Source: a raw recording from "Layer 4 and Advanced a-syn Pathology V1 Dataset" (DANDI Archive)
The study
Alpha-synuclein preformed fibrils, which seed Lewy-like aggregates, were injected into mouse primary visual cortex (V1), and neuronal calcium was imaged there in vivo: in layer 4 at 3-6 months after injection, and in other mice at a later stage.

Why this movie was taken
It is one of many runs collected to follow V1 activity over months. This is a visual stimulation run (labelled DG, read as drifting gratings) in a live Scnn1a-Cre:GCaMP8s mouse, 5 months after injection. The file does not say whether the mouse got fibrils or was a control, and stimulus times are not stored. Two-photon imaging shows GCaMP8s, a calcium indicator targeted mainly to layer 4 excitatory neurons; it brightens when they fire and does not label aggregates. Left: fluorescence, fixed contrast. Right: same field, dF/F against each pixel's 30th percentile in this clip, black 0% to white +111%; fine speckle is noise, embossed edges are tissue motion. Raw rate 10 Hz, 4 raw frames averaged per movie frame (0.4 s); 150 frames, 0-59.6 s, an excerpt (raw frames 42-641 of 1500). Averaging blurs fast events. Frames were rigidly aligned (largest shift 1 px); bleaching not corrected. Spatial scale not recorded; view may be rotated or mirrored.

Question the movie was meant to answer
Which cells in this field change in calcium signal during the visual stimulation run, when, and are changes shared or separate?

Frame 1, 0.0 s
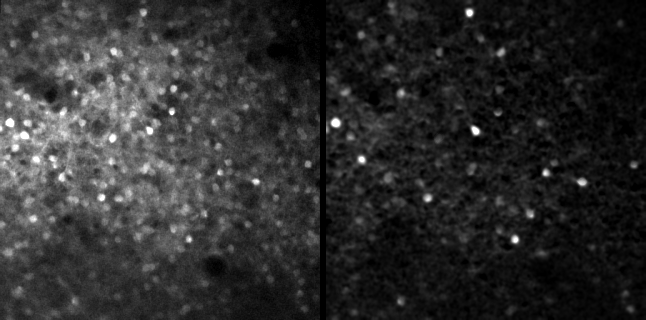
Layer 4 excitatory neurons of mouse V1 fill this field, packed as small round somata within a diffuse glow of GCaMP8s-containing dendrites and axons; the dark, cell-free holes are probably blood vessels. In V1 generally, these neurons receive visual input from the thalamus and excite one another, while local inhibition limits their firing. Spikes open voltage-gated calcium channels, and GCaMP8s brightens as it binds the entering calcium, outlasting the spikes themselves. Mouse V1 neurons with different orientation preferences are intermingled, so a grating would be expected to recruit a scattered subset. The run asks which cells respond, and whether together; across months, the study asks whether seeded alpha-synuclein pathology alters this, though this mouse's treatment is unknown.

At the start, activity is sparse: roughly a dozen scattered somata stand well above their own baselines, others are weakly raised, and most are near rest. One strongly active cell tapers to one side, probably into a proximal dendrite. Several somata with bright raw fluorescence show little dF/F, so they probably hold more indicator or steadily higher calcium rather than having just fired. The neuropil shows no strong field-wide rise, which argues against a large synchronous event now. One frame cannot separate visually driven from spontaneous firing.

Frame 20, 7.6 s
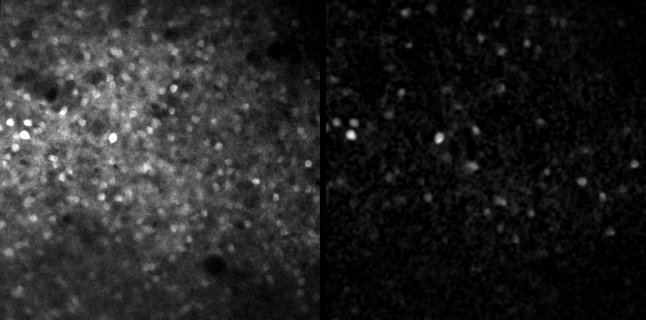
The active ensemble grows, then largely turns over. The initially active neurons keep high calcium for about 4 s and others join. Below the field centre, and again farther left, a neighbour of an already active soma brightens beside it by about 3 s, and an angular soma below and left of the left-of-centre neuron fills with calcium along with its short processes. GCaMP8s normally decays well within that time after brief firing, so the persistent cells were probably spiking repeatedly. Neuropil rises strongly across the field, by roughly 20-30% at 2.8 s, suggesting shared dendritic and axonal activity, perhaps with out-of-focus cells. By 5.2 s that haze and most of these somata have fallen together, as would fit lost common drive or growing inhibition, though a few somata decline more slowly. A smaller shared rise follows at 6.8 s.

Other cells follow separate schedules. The lower neuron of the left-edge cluster switches on at about 3 s and stays high, while a left-of-centre neuron, below its own reference at 2.4 s, becomes strongly active only at 7.2-7.6 s. This handover could reflect a changed grating selecting differently tuned cells, but spontaneous or arousal-linked activity would also fit without stimulus times. Tissue motion at 6.0-6.8 s makes faint changes there unreliable.

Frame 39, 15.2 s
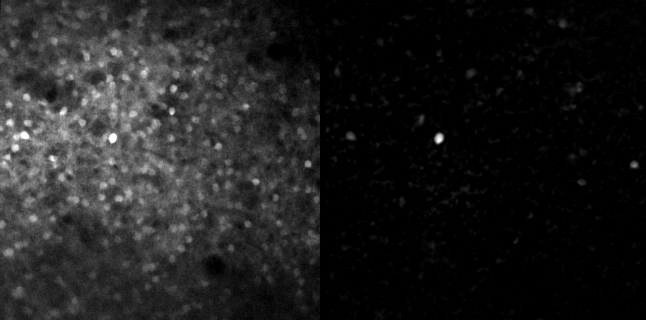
The population falls back toward rest while a few neurons keep firing on their own schedules. The left-of-centre neuron never returns to baseline: its calcium dips at 8.8 s, peaks by 10.8 s, sags at 13.6 s and is high again at 14.8-15.2 s. Because GCaMP8s clears faster than this, the neuron is probably spiking in repeated bouts rather than slowly decaying from one burst.

The three left-edge neighbours are all raised at 7.6 s, but two fade by 11.2 s while the lower one rebounds, so shared elevation gives way to separate firing. A soma near the field centre is active at 7.6-8.8 s, silent at 10.0-11.6 s and back at its earlier strength at 12.0-12.8 s, then fades again. It returns while the left-of-centre neuron is still high, so the two do not simply alternate. They probably draw on different inputs, perhaps different grating preferences.

Neuropil rises briefly twice, at 10.8 s mostly on the left and at 12.0 s more on the right and below, each falling back within about a second. Tissue position barely changes then, so brief shared input that reaches different parts of the network unevenly is the likelier cause.

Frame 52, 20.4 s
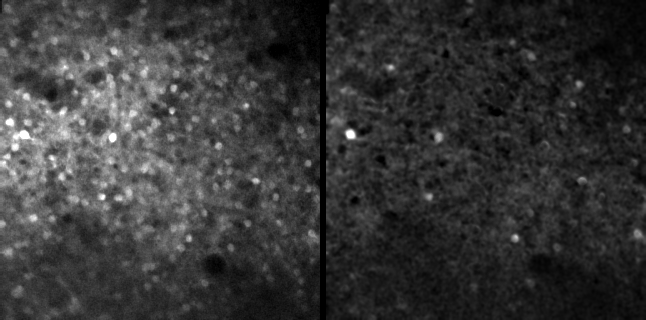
The left-of-centre neuron and the lower left-edge neuron first surge together, then diverge. The left-of-centre cell is strong at 15.2-16.4 s, sags by 17.6 s, rebounds at 18.8-19.2 s and weakens by 20.4 s. The left-edge cell rises modestly to 16.8 s, sags again by 18.4 s, then climbs steeply from 18.8 s to its strongest at 19.6-20.4 s. Their joint upswing argues against a strict either-or switch; each probably receives a different mix of thalamic and local drive.

Other neurons join and leave on their own schedules: a right-edge soma fades by 18.8 s and one near the centre is active mainly around 16.4-16.8 s. From 19.2 s part of the opening ensemble returns, including two lower somata and a top one, so inputs that were effective at the start are probably recurring.

Neuropil flickers, then rises broadly by some 20-30% at 20.4 s, in the lower field as well as the upper. Somata that look dark against it have not lost fluorescence; they merely fail to brighten with their surroundings. That fits calcium entering many dendrites and axons, perhaps through shared visual or arousal-related input, more than a change of focus.

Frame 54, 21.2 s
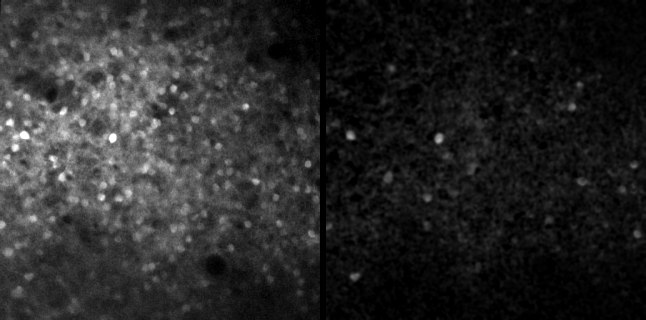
The broad neuropil rise collapses within 0.8 s, leaving a few neurons active on separate schedules. GCaMP8s could clear a brief shared input about this fast. Tissue slides slightly sideways at 20.8 s and back by 21.2 s, but a sideways shift cannot lower fluorescence across the whole field, so fading shared calcium probably explains most of the fall; a small depth change cannot be excluded.

The lower left-edge neuron stays strong through 20.8 s, then drops to moderate calcium at 21.2 s as the left-of-centre neuron rises again. Falling and renewed firing would fit these opposite changes. One lower soma fades by 21.2 s. A soma at the lower right edge, near rest at 20.0 s, switches on at 20.4 s, peaks at 20.8 s and has halved by 21.2 s, while a far lower-left soma appears at 20.8 s and persists. The angular cell below and left of the left-of-centre neuron, active near 3 s, becomes weakly raised at 21.2 s. This staggered recruitment suggests different inputs to individual layer 4 cells.

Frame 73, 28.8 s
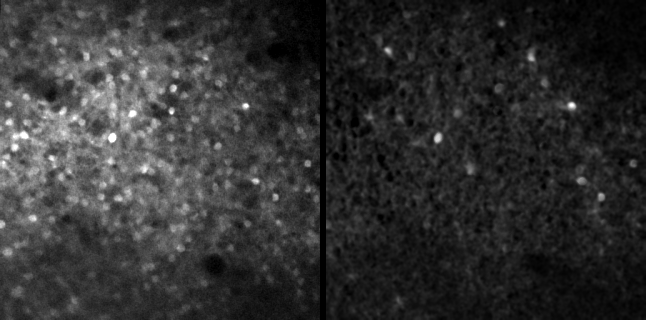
The layer 4 population quiets, then a different ensemble joins the persistent left-of-centre neuron. That cell stays high from 21.6 to 23.6 s, falls to weak calcium by 25.6 s and is strong again at 27.6-28.0 s, so a fresh spiking bout is likelier than slow indicator decay. The lower left-edge neuron instead fades by about 24.8 s and does not return, so these two cells do not simply share drive.

Near the field centre, a soma peaks at 24.8-25.2 s as the left-of-centre neuron declines. By 27.2-27.6 s two neighbouring right-side neurons have switched on almost together, perhaps through common input, and an upper-right neuron that had gone quiet is strongest at 28.8 s.

Neuropil is lowest from 22.0 to 26.0 s, blips at 26.4 s and rises broadly from 27.6 to 28.8 s, consistent with renewed shared input. The image stays sharp, so the smeared edges and dark somata at 28.8 s point to slight sideways movement rather than lost focus. Of the earlier newcomers, the far lower-left soma is nearly gone by 22.4 s; the angular cell below and left of the left-of-centre neuron peaks at 21.6 s and fades soon after.

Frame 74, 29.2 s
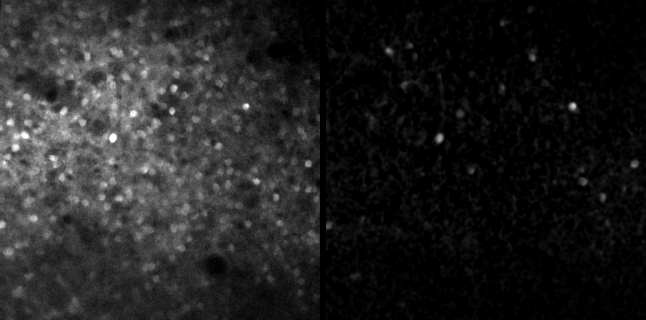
The layer 4 ensemble keeps largely the same members while the diffuse neuropil signal drops across the field within 0.4 s. The left-of-centre and upper-right neurons remain the most active, though both are lower. The two right-side neighbours and the soma near the field centre also weaken but stay above baseline, so the field-wide fall is not a handover to new cells.

Field-average fluorescence falls by about 12%, from every region. Somata across the field also shift slightly in the same direction, but such a sideways slip cannot by itself darken the whole field, and GCaMP8s could lose much of a brief shared signal this quickly. Waning common drive therefore probably explains most of the drop, with a small depth change possible. Because the haze adds to every soma, part of their dimming is lost neuropil; the left-of-centre and upper-right neurons fall by more than the haze did, so their own firing has probably eased too. The right-edge soma holds its weaker signal, which fits continuing activity in some cells rather than a population-wide shutdown.

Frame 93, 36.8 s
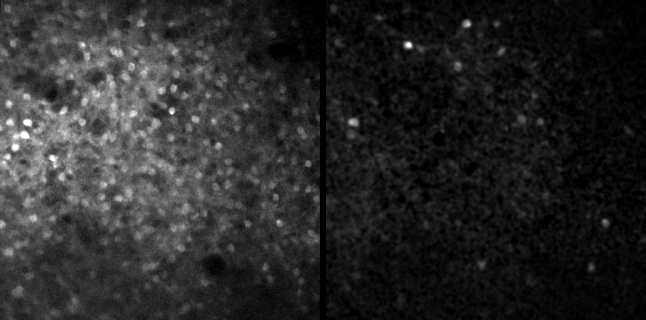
The layer 4 population almost falls silent, then a different ensemble takes over. The left-of-centre neuron fades by 30.4 s and is gone by 31.2 s, while the upper-right neuron fades to a weak remnant, as expected when GCaMP8s clears after spiking stops. A right-of-centre neuron and an upper-left neuron start the recovery at 31.2-31.6 s. The upper-left one is strong from 32.8 to 36.8 s, probably firing repeatedly; a faint streak beside it may be calcium in its proximal dendrite. At 32.4 s a brief neuropil rise arrives with two more somata, one low on each side, that fade over the next second or so. The upper left-edge neuron, next to the lower one that led near 20 s, climbs in steps to 36.0 s and holds, and the lower neighbour joins weakly at 36.8 s. An upper soma strengthens throughout and another joins late. This staggered entry fits separate inputs, perhaps successive gratings.

Neuropil is back near its floor at 33.2-34.0 s and rises again at 35.6-36.4 s, while the strongest somata persist, so their activity is not simply shared haze.

The left-of-centre neuron now sits below its reference. Its frequent firing raised that percentile above true rest, so a soma can look dark without any motion.

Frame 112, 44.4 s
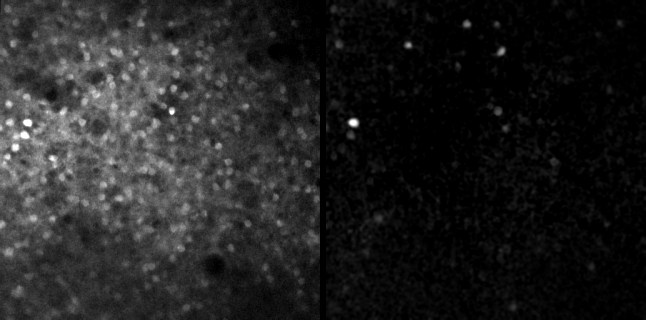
The layer 4 ensemble now holds most of its members for over 7 s, with staggered changes in strength rather than a full handover. The upper left-edge neuron climbs further, is very strong by 38.8 s and stays so to 44.4 s, so it is probably spiking repeatedly. The upper-left neuron instead waxes and wanes: low at 38.4 s, high at 39.6-41.2 s, low at 42.8 s and high again at 43.6 s. Of the upper somata, one is strongest at 38.0-38.8 s, its neighbour at 40.8-43.2 s, and a third below them at 43.2-43.6 s. A pair of neighbours right of the field centre fades after 41.2 s as cells just above and left of them join from 40.8 s. Such overlap fits partly shared drive, perhaps with different tuning or adaptation.

Neuropil falls by 37.6 s, peaks briefly at 39.2 s and again at 40.8 s, is gone by 42.0 s and returns weakly at 43.2 s. The upper-left neuron's surges roughly accompany these rises, whereas the left-edge neuron stays high throughout, so some cells follow the shared drive and others fire independently of it.

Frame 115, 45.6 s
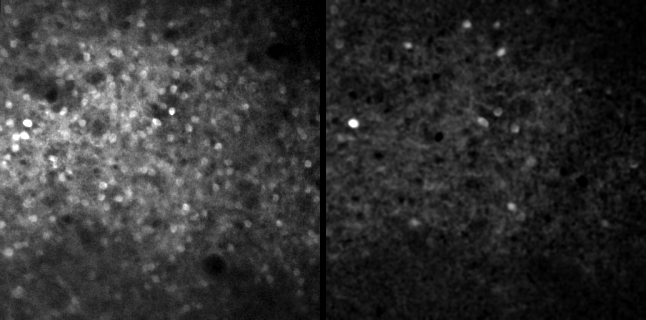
A brief shared drive probably reaches the layer 4 network now, adding new neurons to an ensemble that keeps firing. Neuropil is near its low at 44.4-44.8 s, lifts slightly at 45.2 s and spreads by 45.6 s, strongest across the centre and left and weakest at the right margin. In that last step four somata stand out from the haze: two near the field centre, one below centre and one lower left. All four brighten clearly in raw fluorescence, and an onset within 0.4 s fits GCaMP8s reporting fresh spiking. The left-of-centre neuron, quiet since about 31 s, starts too: its raw fluorescence jumps by about half, although it still lies below its raised reference and so looks dark. A slight tissue shift could add to the haze.

The upper left-edge neuron stays very high and the upper somata persist without a matching jump, so the drive recruits selectively. An established central cell strengthens to 45.2 s and weakens as its new neighbours appear. Broad neuropil rises have so far tended to recur about every 4 s, with weak cycles and extra rises between. Repeated grating presentations would produce such regularity, but the presentation interval is not recorded.

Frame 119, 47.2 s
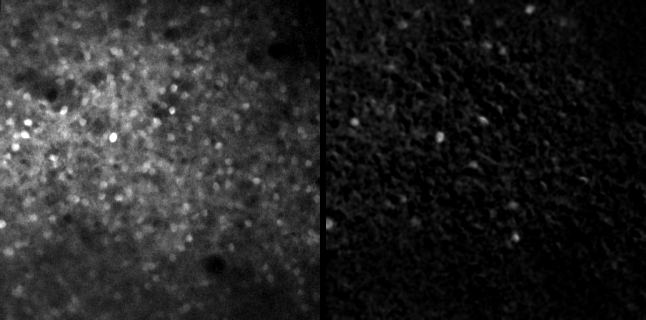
The ensemble that held for more than 10 s now gives way, as the left-of-centre neuron fires again after about 15 s of quiet. Its soma, already brightening at 45.6 s though still below its reference, doubles its resting raw fluorescence by 46.0 s and is still high at 47.2 s, which fits calcium entry during a sustained spiking bout. The dF/F understates this, because earlier activity raised its reference. Starting with the shared neuropil rise and then outlasting it, the neuron probably turned common drive into firing of its own.

The upper left-edge neuron is still very high at 46.0 s, then falls in steps to moderate calcium by 46.8 s, as if its firing slows while indicator calcium clears. The two neurons overlap, so direct suppression of one by the other is not required; changed feedforward drive, perhaps a new grating, could produce both.

The shared neuropil rise has halved by 46.4 s, and most of its recruits and the older upper somata weaken. A top-edge soma, one at the lower left edge and one below centre strengthen by 47.2 s, although tissue motion makes the weakest changes then unreliable.

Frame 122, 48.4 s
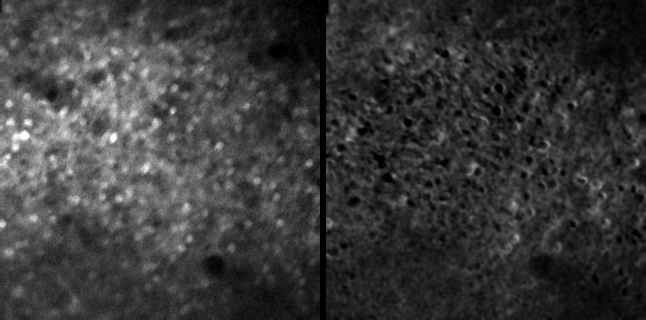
The layer 4 ensemble is still turning over when tissue movement interrupts the reading. The left-of-centre neuron surges at 47.6 s and is weaker by 48.0 s, while a soma below centre strengthens and largely holds to 48.0 s. At 48.0 s a neuron near the field centre and one at lower left stand out, the first also brightening in raw fluorescence, so both have probably begun fresh spiking. The top-edge soma fades.

At 48.4 s somata across the field turn dark with bright crescents along one side, and the raw image blurs. Many of these cells were not frequently active, so an elevated reference cannot explain it; the brain has probably shifted sideways and in depth. The left-of-centre neuron's apparent loss of dF/F is therefore not proof that it stopped firing.

Neuropil, already raised at 47.6-48.0 s, climbs broadly too, which may mix defocused somata with real shared activity, perhaps from running or arousal. The climb falls close to the roughly 4 s beat of earlier shared rises, so a grating-linked component is also possible.

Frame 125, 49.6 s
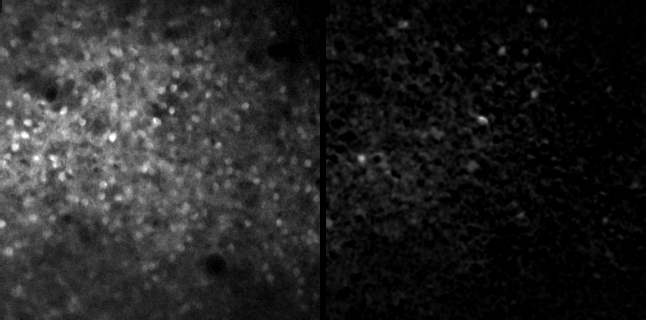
A shared rise in calcium probably outlasts the worst of the movement, then leaves a few layer 4 neurons firing separately. At 48.8 s fewer somata are dark and the image sharpens again, yet neuropil climbs further, to roughly 30% above its quiet level across nearly the whole field. Sharp focus makes real dendritic and axonal activity likelier than at 48.4 s, although a lingering depth shift could add to it. Angular somata with fine processes also light up briefly, as calcium would in cells driven hard enough to load their dendrites.

Three left-side somata stand out from that haze, then diverge. One near the left-edge cluster stays strong to 49.6 s, probably still spiking. A neighbour below it halves by 49.2 s and is nearly gone by 49.6 s. The third is not the recurrently active left-of-centre neuron but a soma touching its upper left side; it fades over the same interval, while the recurrent neuron itself has fallen well below its earlier level. Near the field centre another neuron strengthens from 49.2 to 49.6 s as neuropil collapses, so its calcium does not follow the shared signal. Its lopsided edge means residual motion may exaggerate the rise. Waning common drive and returning focus could both explain the collapse.

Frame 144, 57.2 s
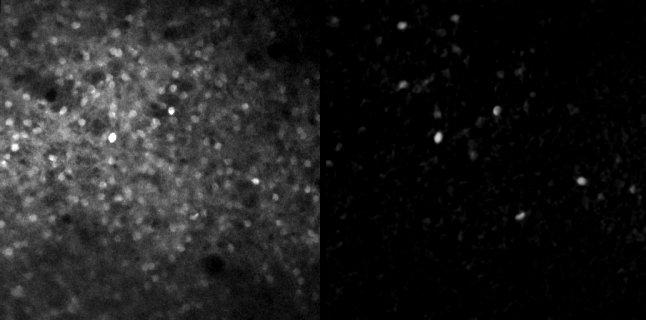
A new layer 4 ensemble assembles cell by cell and keeps firing through changes in the shared signal. An upper soma switches on abruptly at 50.0 s, doubling its raw fluorescence within 0.4 s, and stays very active to 51.2 s; it weakens by 54.0 s and surges again at 54.8 and 56.4 s. The left-edge soma fades steadily and the lopsided one near the centre falls after 50.0 s, both at a rate ordinary indicator decay could explain. A right-side neuron is strong from 52.0 to 56.4 s, and the left-of-centre neuron, moderate at first, is very high from 52.8 s. Both also brighten in raw fluorescence, so they are probably spiking repeatedly. A soma between them near the field centre climbs more gradually, and one upper-left cell is raised at 53.2 s and strongest at 54.8-55.2 s.

Neuropil rises briefly at 52.8 s, faintly at 54.4-54.8 s and again at 56.0 s, with almost none between. Slight motion may inflate the 56.0 s haze. A soma below centre surges at 56.4-56.8 s as neuropil falls away and is already declining at 57.2 s. Persistent firing despite low neuropil suggests cell-specific visual or recurrent drive, with tuning untested here.

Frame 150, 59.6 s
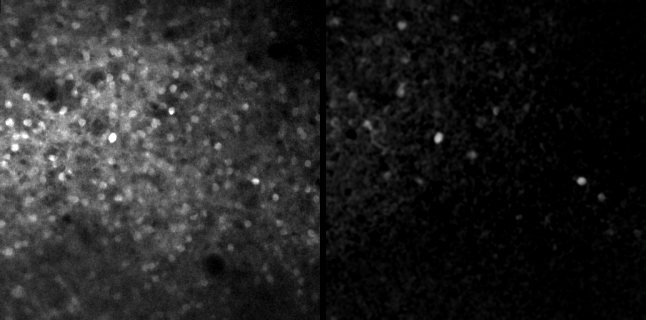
A recurring layer 4 neuron reveals its dendrites while the established ensemble keeps firing. The angular cell below and left of the left-of-centre neuron, active earlier near 3 s and 21.6 s, shows calcium weakly at 57.6 s. By 58.0 s it fills the soma and thin processes on opposite sides, and raw fluorescence brightens too. Backpropagating spikes or dendritic input could load these dendrites; averaging hides which came first. The signal fades by 59.6 s, when a second cell, just right of the left-edge cluster, brightens with a long curved process of its own. The left-of-centre and right-side neurons stay strongly active, probably spiking repeatedly. A neighbour of each strengthens by 58.0 s and later weakens, and the soma below centre drops by 57.6 s.

Neuropil, nearly absent until 58.4 s, rises across most of the field by 58.8-59.2 s, then retreats mainly to the left by 59.6 s. Embossed edges at 58.8 s mean motion contributes, but the haze outlasts them, so shared input is plausible. Over this minute, cell-specific firing outlasts brief, shared rises. Those rises tend to recur about every 4 s, which makes a link to the gratings likely, but without stimulus times it stays an inference.

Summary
Layer 4 neurons combine thalamic input, recurrent excitation and local inhibition; in mouse V1, thalamic input sets their tuning and similarly tuned cortical input amplifies it [PMC5199194]. Spiking admits calcium, which GCaMP8s reports with some delay. Here, small, changing groups of neurons were active. About a dozen scattered somata stood out at 0 s and roughly thirty by 3-4 s; that group largely turned over by 7.6 s, and part of it returned near 20 s. The left-of-centre neuron then fired in repeated bouts to about 30 s, overlapping the lower left-edge neuron. After near silence at 30-31 s, an upper-left neuron and the upper left-edge neuron took over. That ensemble held to about 46 s, when the left-of-centre neuron returned with a shared rise. Motion obscured activity at 48.4 s. From about 50 s another group formed; the left-of-centre neuron and a right-side neuron remained active at 59.6 s. Neuropil rose repeatedly for seconds or less across the whole field, while persistent somata outlasted those rises.

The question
The movie answers this partly. It shows clearly that individual neurons change at different times: the left-of-centre cell is strong at 22 s, below its reference at 36.8 s and strong again at 59.6 s, while different left-edge neighbours lead at 20 and 36.8 s. Some changes are shared, such as the recruitment of several somata with neuropil at 45.6 s, but most ensembles assemble and disband with overlap. The shared neuropil signal recurs about every 4.0 s, accounting for nearly 30% of its fluctuation, and measured tissue displacement shows no such rhythm. The same period appears in two other grating runs from this mouse and one from another, but not in a grating run from a third mouse or in a spontaneous run from a fourth. A visually driven component is therefore likely, though the stimulus cycle is not recorded. Few individual cells follow that beat, so their tuning remains open. Motion is a serious problem mainly at 48.4 s, and weak cells remain doubtful. The movie cannot address alpha-synuclein effects, because treatment is unknown.

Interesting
1. The left-of-centre neuron fires in recurrent bouts separated by about 15 s of quiet. It may be broadly tuned, strongly connected or unusually excitable. The bouts are nearly certain; the cause is not. Align all 1500 frames to gratings, then compare spontaneous activity and the same cell across months.

2. Neuropil rises every 4 s or so, yet dissociates from somatic firing: at 42.0 s neuropil is low while the upper left-edge neuron stays very active. Elsewhere in V1, layer 2/3 neuropil follows gratings more reliably than nearby somata and fluctuates coherently across the field [PMC5519560]; shared axonal input or arousal could add to it. I am fairly sure of the dissociation and rhythm, less sure of the source. Check the rhythm against the stimulus log, record running and pupil size with a calcium-insensitive reference fluorophore, and image thalamic axons separately.

3. Adjacent left-edge neurons lead at different times: the lower one near 7 and 20 s, the upper one from 36 to 46 s, although both are raised at 6.8 s. Common input may combine with individual tuning or inhibition. Confidence is moderate, given few events and possible signal mixing. Measure tuning and trial-to-trial correlations after neuropil correction, then test connectivity with single-cell optogenetics.

